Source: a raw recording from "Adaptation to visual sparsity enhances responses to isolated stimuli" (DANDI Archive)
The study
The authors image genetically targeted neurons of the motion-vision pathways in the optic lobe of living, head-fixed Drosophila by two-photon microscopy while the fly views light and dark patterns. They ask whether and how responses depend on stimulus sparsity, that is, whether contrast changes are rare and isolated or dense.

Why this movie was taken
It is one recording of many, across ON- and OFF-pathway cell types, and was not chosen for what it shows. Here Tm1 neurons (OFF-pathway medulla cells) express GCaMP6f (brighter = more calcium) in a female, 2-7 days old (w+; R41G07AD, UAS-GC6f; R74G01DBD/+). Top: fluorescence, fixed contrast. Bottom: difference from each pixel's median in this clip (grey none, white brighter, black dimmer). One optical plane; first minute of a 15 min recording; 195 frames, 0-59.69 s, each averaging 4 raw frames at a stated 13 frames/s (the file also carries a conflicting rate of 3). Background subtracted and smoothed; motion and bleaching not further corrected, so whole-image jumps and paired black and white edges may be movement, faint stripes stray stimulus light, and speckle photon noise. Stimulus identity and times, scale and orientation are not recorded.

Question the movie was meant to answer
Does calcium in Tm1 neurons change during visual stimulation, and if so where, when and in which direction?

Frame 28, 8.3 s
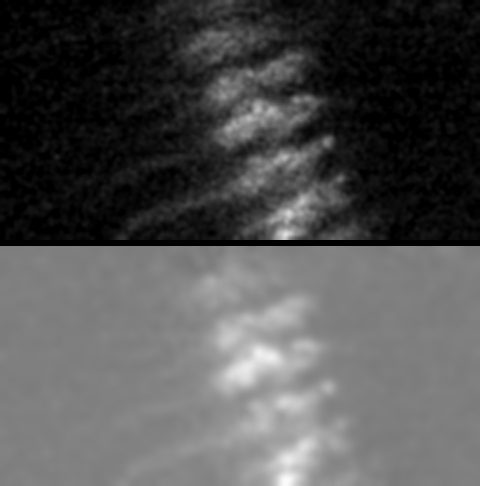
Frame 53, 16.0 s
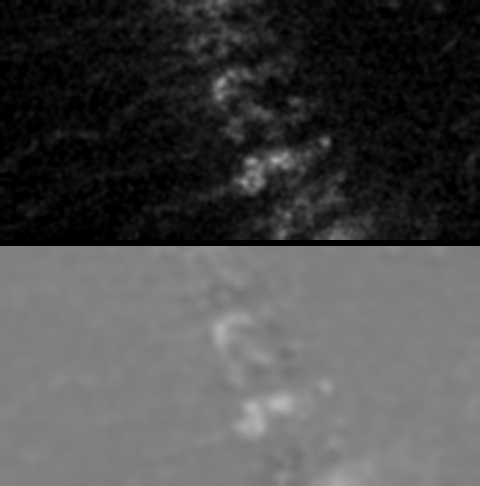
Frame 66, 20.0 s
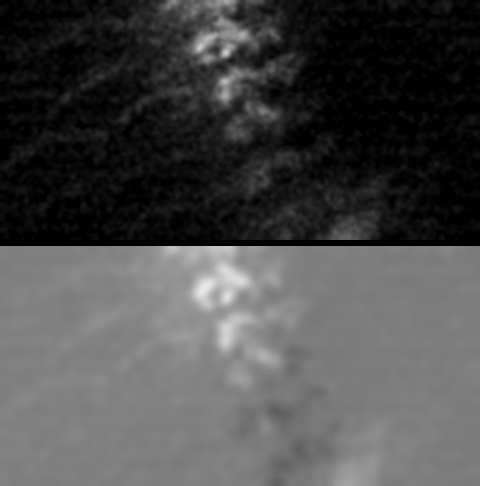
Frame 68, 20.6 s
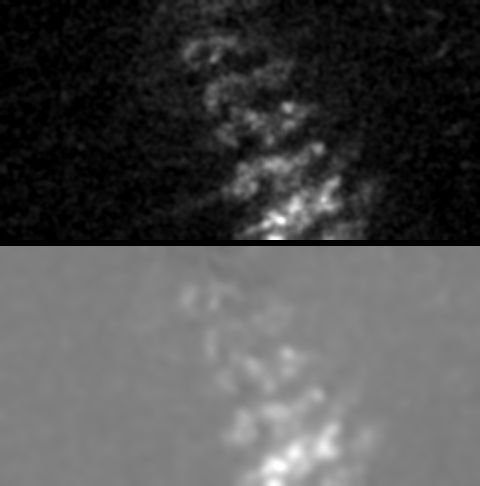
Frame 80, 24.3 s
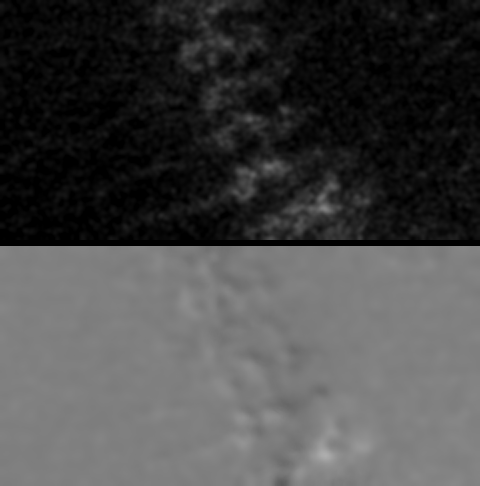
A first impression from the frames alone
Sweeps along the Tm1 row reverse direction in a short-long rhythm within a 24.3 s repeat. Frames: calcium passes upper-to-lower near 8.3, 20.3, 32.9, 44.9 and 57.2 s, and lower-to-upper near 24.9 and 49.2 s, with weaker lower-first or middle-to-upper versions near 12.6-12.9 and 37.2-37.5 s. Each upper-first sweep before the last is followed about 4.5 s later by the opposite one, then there is a gap of about 7.5-8 s. The lower-first sweeps alternate weak and strong. A fixed delay between cells cannot reverse. Knowledge: Tm1 is columnar, OFF-driven and not direction-selective. Inference: dark edges or bars cross the receptive fields one way and then back, and the weak versions may differ in contrast, orientation or path. Times assume the stated frame rate.

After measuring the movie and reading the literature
Fly visual cells light up in reversing waves
A row of fly visual cells lit up one after another, first in one direction and about 4.4 seconds later in the other, for about two rounds of a 24-second schedule, best explained by an unrecorded edge or bar crossing the fly's view back and forth.

What is missing comes first: there is no stimulus log, and only one minute of fifteen, so the cause is inferred and the rhythm covers about two cycles.

Tm1 cells sit in repeating columns, neighbours looking at neighbouring points of the visual field. A dark edge crossing that field should light their terminals in sequence, and in reverse when it returns. This movie looks like that. In 9 of 9 listed events the terminals follow the claimed order, five from the top and four from the bottom, with lags of about 0.07-0.14 s per terminal. Seven keep their direction whatever window is used; those at 8.3 and 57.2 s do so in 12 of 16. Pixel timing confirms the four strong events. One frame averages four raw frames and lasts 0.31 s, so the lags come from the balance of brightness across one to three frames. Averaging blurs all terminals alike and cannot reverse their order.

The tissue jumps at several events. Terminals and axons almost always shift together, and all nine orders survive without alignment.

Each reverse sweep follows after 4.4-4.5 s, then a pause of 7.4-8.1 s. The whole pattern repeats at 24.3 s (p 0.015). Strength alternates in both directions, a correction to the first reader: a strong and a weak block of about 12.2 s each. Against a perfect schedule, activity between events does not repeat, a synchronous rise at 4.6 s has no partner, and the strong sweep expected near 0.6 s is absent.

Reversing sweeps appear in 3 of 5 other movies: one Tm1 fly, where 3 of 4 candidates pass, and two T4/T5 flies, 4 of 4 and 2 of 2. These three are all first-minute clips; the two mid-recording clips show none. That suggests a probe of moving edges or bars at the start, as another group describes for T4/T5 (PMC13211874), but start versus middle is confounded with fly and cell type. The 24.3 s period itself is absent in 4 of the 5 and borderline in one, so I claim it for this recording only.

Intrinsic waves, fixed latencies, flashes and scan order do not easily reverse on schedule. Whether the weak block is light bars, low contrast or another path cannot be settled.

The nearest paper I opened maps confined OFF receptive fields in Tm1 terminals (PMC8371135); a reversing sweep follows from it. The source paper was unreadable beyond its abstract. The observation is sound, a moving stimulus is very likely, and the biology is ordinary.

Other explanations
1. Tissue movement or focus change making the order. Jumps are event-locked (5.5 versus 1.9 px per frame, p 0.005) and several coincide with upper-bright frames. Against: terminals and axons shift together except the T1 patch in frame 146; 9 of 9 signs hold without registration. About 4%; depth motion could still change amplitudes.
2. Intrinsic wave among Tm1 cells. Against: reversal on a schedule and similar sweeps in T4/T5. About 3%.
3. Scan order or 4-frame averaging. Averaging blurs timing equally for all terminals and raster order is fixed, so neither can reverse the sequence; averaging does limit the lag values. Under 1%.
4. Full-field flashes with fixed latency differences between cells: cannot reverse. About 1%; may fit the 4.6 s event.
5. Weak versus strong block: light versus dark bar (response at the trailing dark edge could explain lateness both ways), lower contrast, or oblique path. Not separable here.

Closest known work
Nearest: PMC8371135 (opened at passages). GCaMP6f in Tm1 axon terminals responds positively to dark bars within a confined region of the screen, alike for horizontal and vertical bars, and not to light bars. Same: Tm1 terminals, confined OFF receptive fields, from which ordered sweeps follow. Differs: single-terminal maps, no reversing sweep along a row shown in the passages read. Left as new: only this direct view of it, and the unexplained strong-weak alternation.
PMC13211874 (opened at passages): another group starts T4/T5 recordings with ON and OFF edges in four directions to choose regions of interest, and shows columnar C2/C3 cells responding to edges without direction preference. Same: the kind of initial probe I infer. Differs: laboratory, cell types, 20 deg/s edges.
PMC10673857 (opened at passages): colour and motion; no equivalent seen.
PMC6338461 and PMC5582866 (search openings only): background.

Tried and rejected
Motion as the source of the order: rejected. Slope alone as a detector: unspecific. First centroid windows in a check were too wide and gave three discordant signs for single terminals; shorter windows used, and window choice then tested (8.3 and 57.2 s hold in 12 of 16). The 24.3 s cycle as a property of all activity: rejected. The 24.3 s cycle as general across flies: not supported, absent in 4 of 5. 'Only lower-first sweeps alternate': corrected. The fourth sweep in rec_16123772 as a replicate: fails the pixel test. The roll-null maximum of 1.0 in a check includes an unshifted match and is not used. Speed in degrees not computed: scale and column spacing unrecorded.

